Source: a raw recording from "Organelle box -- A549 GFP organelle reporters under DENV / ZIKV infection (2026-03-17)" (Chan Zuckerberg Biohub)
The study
Live A549 human lung adenocarcinoma cells, each well carrying one GFP-tagged organelle marker (NPM1, H2BC21, ACTB, SLC3A2 or G3BP1), were imaged in 3D every 6 h on a spinning-disk confocal in two uninfected wells, one dengue virus well and one Zika virus well.

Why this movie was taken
It is one field of many in a systematic collection of organelle reporters under infection; it was not chosen for what it shows. Zika virus was added to this well (D5); the dose is not given, and no channel reports which cells are infected. Left: GFP-tagged G3BP1, a marker for stress granules, as a maximum projection that may not span the whole cell depth (gamma 0.7; the brightest parts can saturate). Right: label-free phase reconstructed from brightfield, one plane. Scale 0.353 µm per pixel. There are 5 frames, at 0, 6, 12, 18 and 24 h after the first, which was taken a few hours after virus addition. Cells can move, divide or detach unseen between frames. Bleaching, drift and focus are not corrected. Uninfected (A5, B5) and dengue (C5) fields share the marker, layout and contrast.

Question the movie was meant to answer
Do the distribution and brightness of G3BP1, and the shape and number of the cells, change over 24 h in a Zika virus-treated well, and if so, when and in which cells?

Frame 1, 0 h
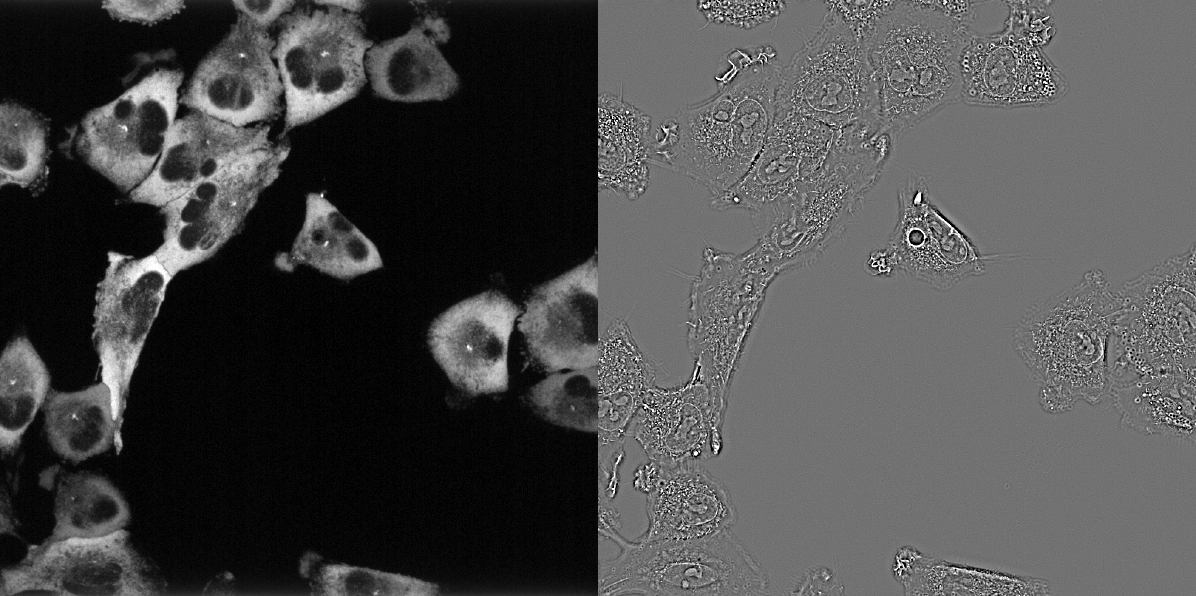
These A549 lung carcinoma cells carry GFP on G3BP1, an RNA-binding protein that normally stays dispersed in the cytoplasm. When stress blocks translation initiation, usually through eIF2α phosphorylation, stalled mRNAs are released from ribosomes and G3BP1 condenses with them into stress granules. Zika RNA made on ER membranes can trigger this through the dsRNA sensor PKR, but in other studies Zika suppresses granule assembly and uses G3BP1 to support its replication. The well can therefore show granules, no granules, or a subtler redistribution.

A few hours after virus addition, the cells look largely unstressed by this measure: G3BP1 fills the cytoplasm and is excluded from the nuclei, with no field of scattered granules. Many cells instead hold one or two compact foci, often beside the nucleus. Their low number argues against a classical stress-granule response; they may be centrosome-associated or small reporter aggregates. Several cells have lobed or multiple nuclear profiles, common enough in this aneuploid line that infection need not be invoked. The cells are spread in loose islands with free space around them, while one isolated, angular cell contains a large round vacuole-like body that excludes G3BP1. Which cells are infected is unknown.

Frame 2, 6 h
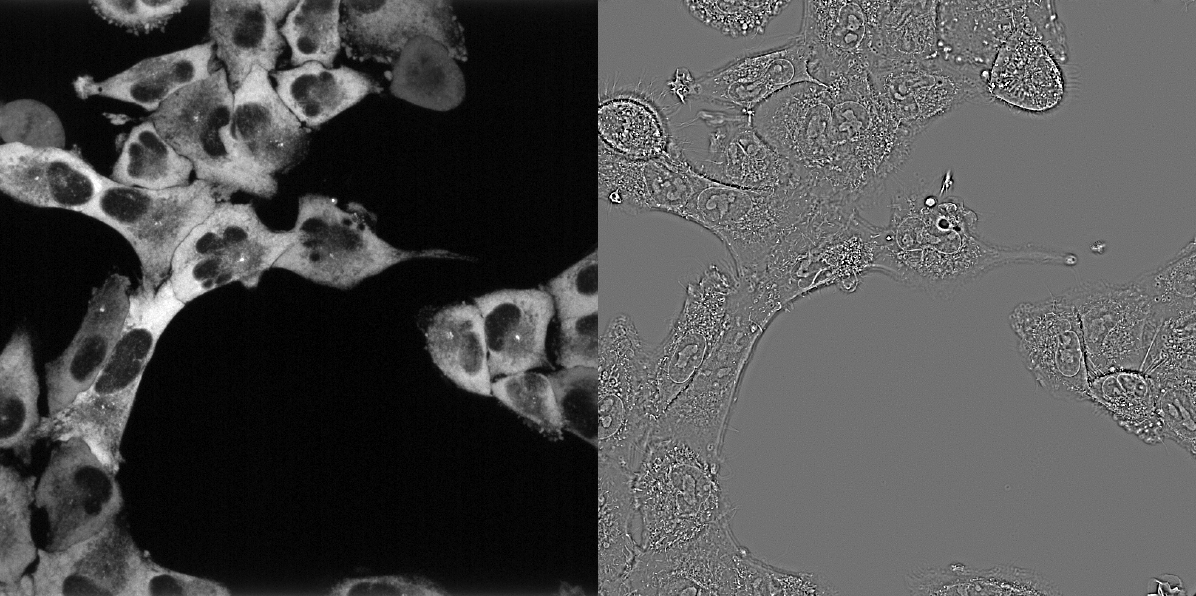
The cells keep migrating and apparently cycling, with no translation-arrest response visible: G3BP1 remains dispersed in the cytoplasm, and the one or few small foci per cell still sit beside the nucleus. Their persistence fits a stable perinuclear structure better than newly formed stress granules.

Two cells, at the island's upper edges, have rounded up, and G3BP1 is nearly uniform through them with no nuclear void. Nuclear envelope breakdown would allow this mixing, and the one on the left has retraction fibres around it and a faint dark band that could be a chromosome plate. Mitosis is therefore likelier than virus-induced death, though no division was caught.

The island is now more crowded and joined by smooth, concave edges, suggesting tension across adherent cells. The formerly isolated vacuolated cell, probably the same one, now touches the island and trails a long, thin process, while its large vacuole appears replaced by smaller bodies. Early Zika replication could still be under way undetected.

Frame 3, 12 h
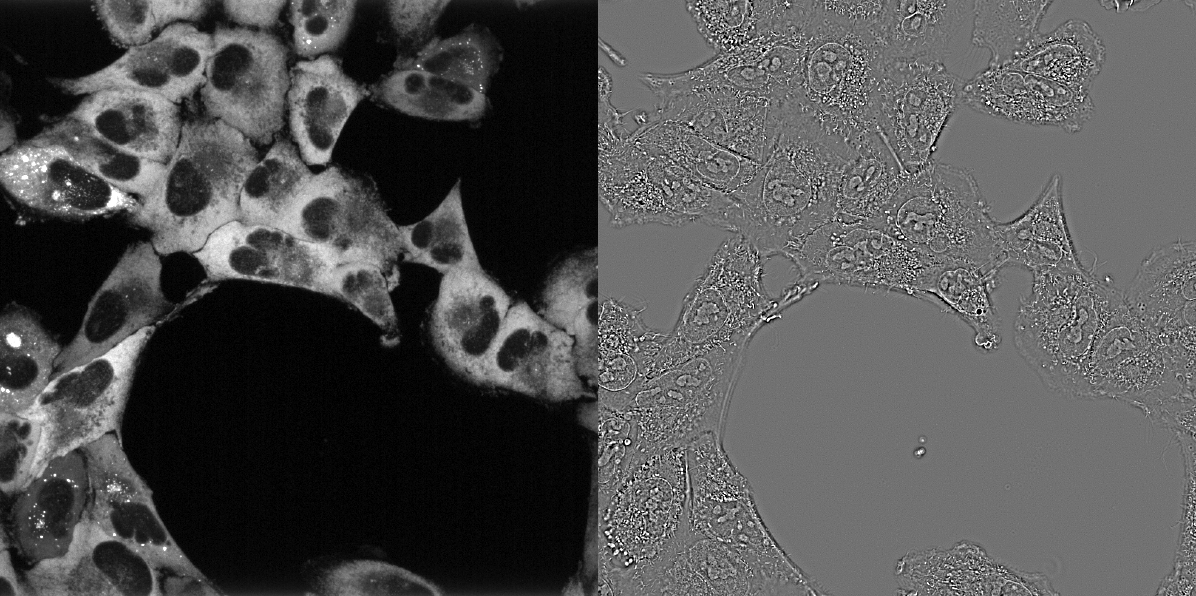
A minority of cells have now condensed G3BP1 into many cytoplasmic bodies, the first stress-granule-like response here. It is clearest in the bright cell at the island's left edge and in a few cells of the lower-left cluster, one with a large irregular mass; the spots over nuclei probably lie above or below them in the projection. Most neighbours keep G3BP1 dispersed, arguging against a stress shared by the whole well. Cells at different stages of infection would explain this patchiness, but the pathway is open: viral double-stranded RNA can activate PKR and so build stress granules, or activate RNase L, whose mRNA decay yields smaller, rounder G3BP1 bodies in A549 cells (PMC7008361). Individual stress or reporter aggregation remains possible, especially for the largest bodies.

The responding cells remain attached and spread, so granule formation is not accompanied by obvious death. Where the upper-right rounded cell stood, two flattened cells now lie side by side, favouring mitotic exit over death; only one of them carries fine puncta, while its partner keeps G3BP1 dispersed. Cells still migrate: an angular cell now bridges the two islands, while the left bridge has thinned to a strand beside a new gap.

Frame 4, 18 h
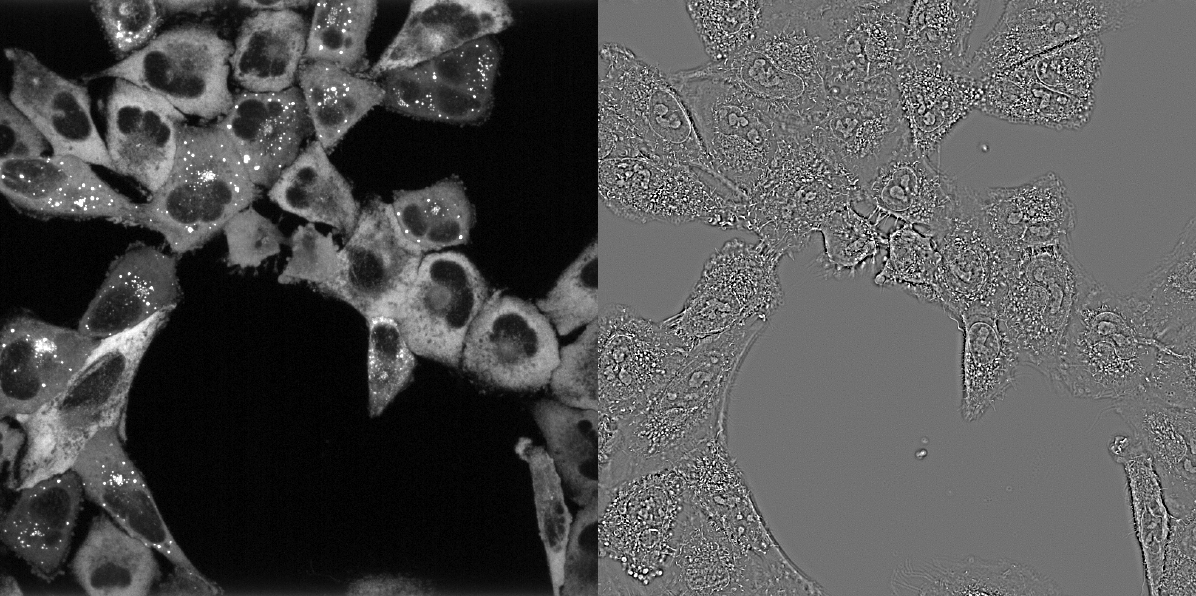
The G3BP1 response has spread from a few cells to roughly a third to half of this field, including cells in the island's centre that were granule-free at 12 h. These cells now hold many discrete, mostly round bodies about 1 µm across, some crowded beside the nucleus and others scattered outward. Their dispersed G3BP1 is often dimmer than in granule-free neighbours, so uniform bleaching cannot explain it; condensation, reduced protein synthesis and a low starting reporter level may all contribute. In the upper-right pair, dim from the start, the dispersed pool has roughly halved since 12 h as both cells filled with granules.

Delayed, cell-by-cell onset fits viral RNA accumulating at different rates. PKR is one candidate trigger: in A549 cells infected with Zika, eIF2α phosphorylation depended on PKR and rose only after 12 h of infection (PMC10653888). The small, round shape would equally suit RNase L-dependent bodies, which contain G3BP1 but need neither PKR nor stalled initiation (PMC7008361). Granules persist in early responders, but six-hour sampling cannot distinguish stable bodies from repeated assembly.

At the island's lower edge, two small, spiky cells with little nuclear void replace a larger cell, probably its recently divided daughters, though retraction is possible. Responding cells remain mostly attached, with no widespread death.

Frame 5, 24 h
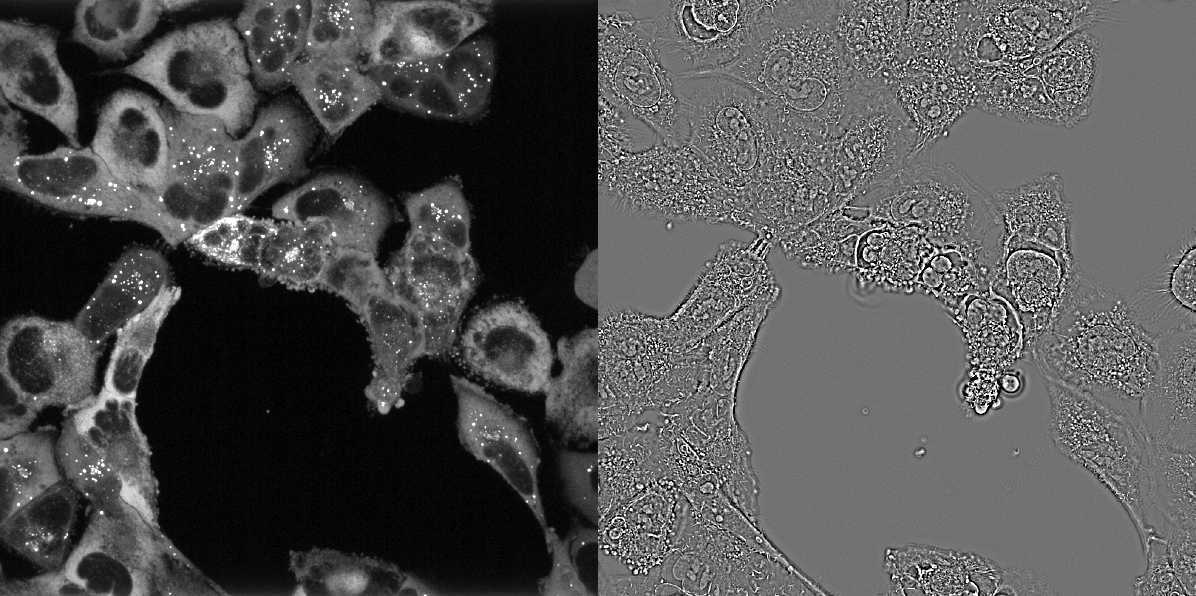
The response has now moved from granule formation to visible cell damage in part of the island, while granules have reached about half of the cells. Cells along its lower edge have contracted, their margins covered in blebs and interiors packed with round bodies, some vacuole-like and others perhaps nuclear lobes, while G3BP1 granules remain. The tapered cell granular at 18 h is probably the one now ending in large blebs. Beside it, a previously granule-free cell with a crescent nucleus has apparently shrunk and filled with small granules within six hours.

Blebbing implies actomyosin contraction against a weakened cortex, as in early death; Zika also induces cytoplasmic vacuoles in neural progenitors (PMC9555206). Infection is therefore a plausible cause, but granules need not be: many granular cells higher up remain flat, and some neighbours still keep G3BP1 dispersed. At the left, the cell in the place of the one with a large G3BP1 mass at 12 h and a dense cluster at 18 h now has only faint specks and a brighter dispersed pool. If it is the same cell, its granules have dissolved and released G3BP1, but a neighbour may have moved in. A smooth, rounded cell at the right edge, without a nuclear void, may be mitotic.

The two spiky cells seen at 18 h can no longer be told apart from the damaged cells in their place, so whether they were daughters that then collapsed or cells already retracting stays open.

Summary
A549 cells keep G3BP1 dispersed in the cytoplasm until stress stalls translation and releases mRNA, with which it condenses into stress granules. Viral double-stranded RNA can trigger this through PKR, although Zika blocks granule assembly in some settings; in A549 cells it can instead activate RNase L, giving small round G3BP1 bodies independent of PKR (PMC7008361). At 0 and 6 h the cells held dispersed G3BP1 with only one or a few perinuclear foci, and they moved into a more crowded island. Two cells rounded up at 6 h, probably in mitosis. By 12 h a minority had many granules, by 18 h roughly a third to half did, with a dimmer dispersed pool, and by 24 h about half. At 24 h granules persisted in many flat, attached cells, and possibly dissolved in one, while cells along the island's lower edge had contracted, blebbed and filled with round bodies. This staggered onset fits infection advancing at different rates in different cells, but neither infection, PKR or RNase L activity nor translation was measured.

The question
Largely answered for this well. G3BP1 distribution clearly changes: the 0 and 6 h frames lack scattered granules, a minority of cells has them at 12 h, and they are widespread but still patchy at 18 and 24 h. A second field of this Zika well follows the same course and a dengue field shows fewer granular cells from 18 h. Three uninfected fields from two wells stay almost free of granules, with a single granular cell at 12 h in one, so culture or imaging alone does not produce the response. Typical G3BP1 brightness within cell-covered area falls by about 15% from 0 to 24 h here, but rises by about 20–25% in two uninfected fields and falls by about 8% in the third, so bleaching alone is an unlikely explanation. Cell shape changes most at 24 h, in the lower-edge cells; two spiky cells at 18 h may be its start. Cells cover 30% of the field at 0 h and 50% at 24 h, against 33% to 89% in an uninfected field of similar starting density, which suggests slower expansion, though division, spreading and migration cannot be separated. The association with virus is good, but with one Zika well and no infection marker, which cells are infected remains unknown.

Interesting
1. Some granule-free cells have crescent nuclei curved around a compact, round G3BP1-containing area, at 18 h in the island's lower right and at 24 h near its top and at lower left. In other human cell lines Zika builds a large toroidal replication compartment beside the nucleus (PMC13517270), so these cells might be infected before granules appear; one of them apparently filled with granules and shrank by 24 h. Low confidence, because lobed and crescent nuclei were present here by 6 h and are common in uninfected fields. Test: stain for dsRNA, NS3 and ER, and score nuclei against uninfected wells.

2. Granular cells often have less dispersed G3BP1 than their neighbours at 18 h, and in the upper-right pair it fell by about half as granules formed. This could reflect condensation, reduced synthesis or cell spreading; the small round bodies could be PKR-dependent stress granules or RNase L bodies. Moderate confidence in the difference, low in its cause. Test: integrate the 3D signal per cell, measure puromycin incorporation and phospho-eIF2α, and repeat in PKR- and RNase L-knockout cells.

3. Damage and granules are only loosely coupled: the upper-right pair stayed granular and flat from 18 to 24 h, while a granule-free cell apparently shrank and filled with granules within six hours. Collapse may therefore follow a separate pathway. Moderate confidence. Test: image every 10–15 minutes with a caspase reporter, with and without G3BP1/2 loss or PKR inhibition.

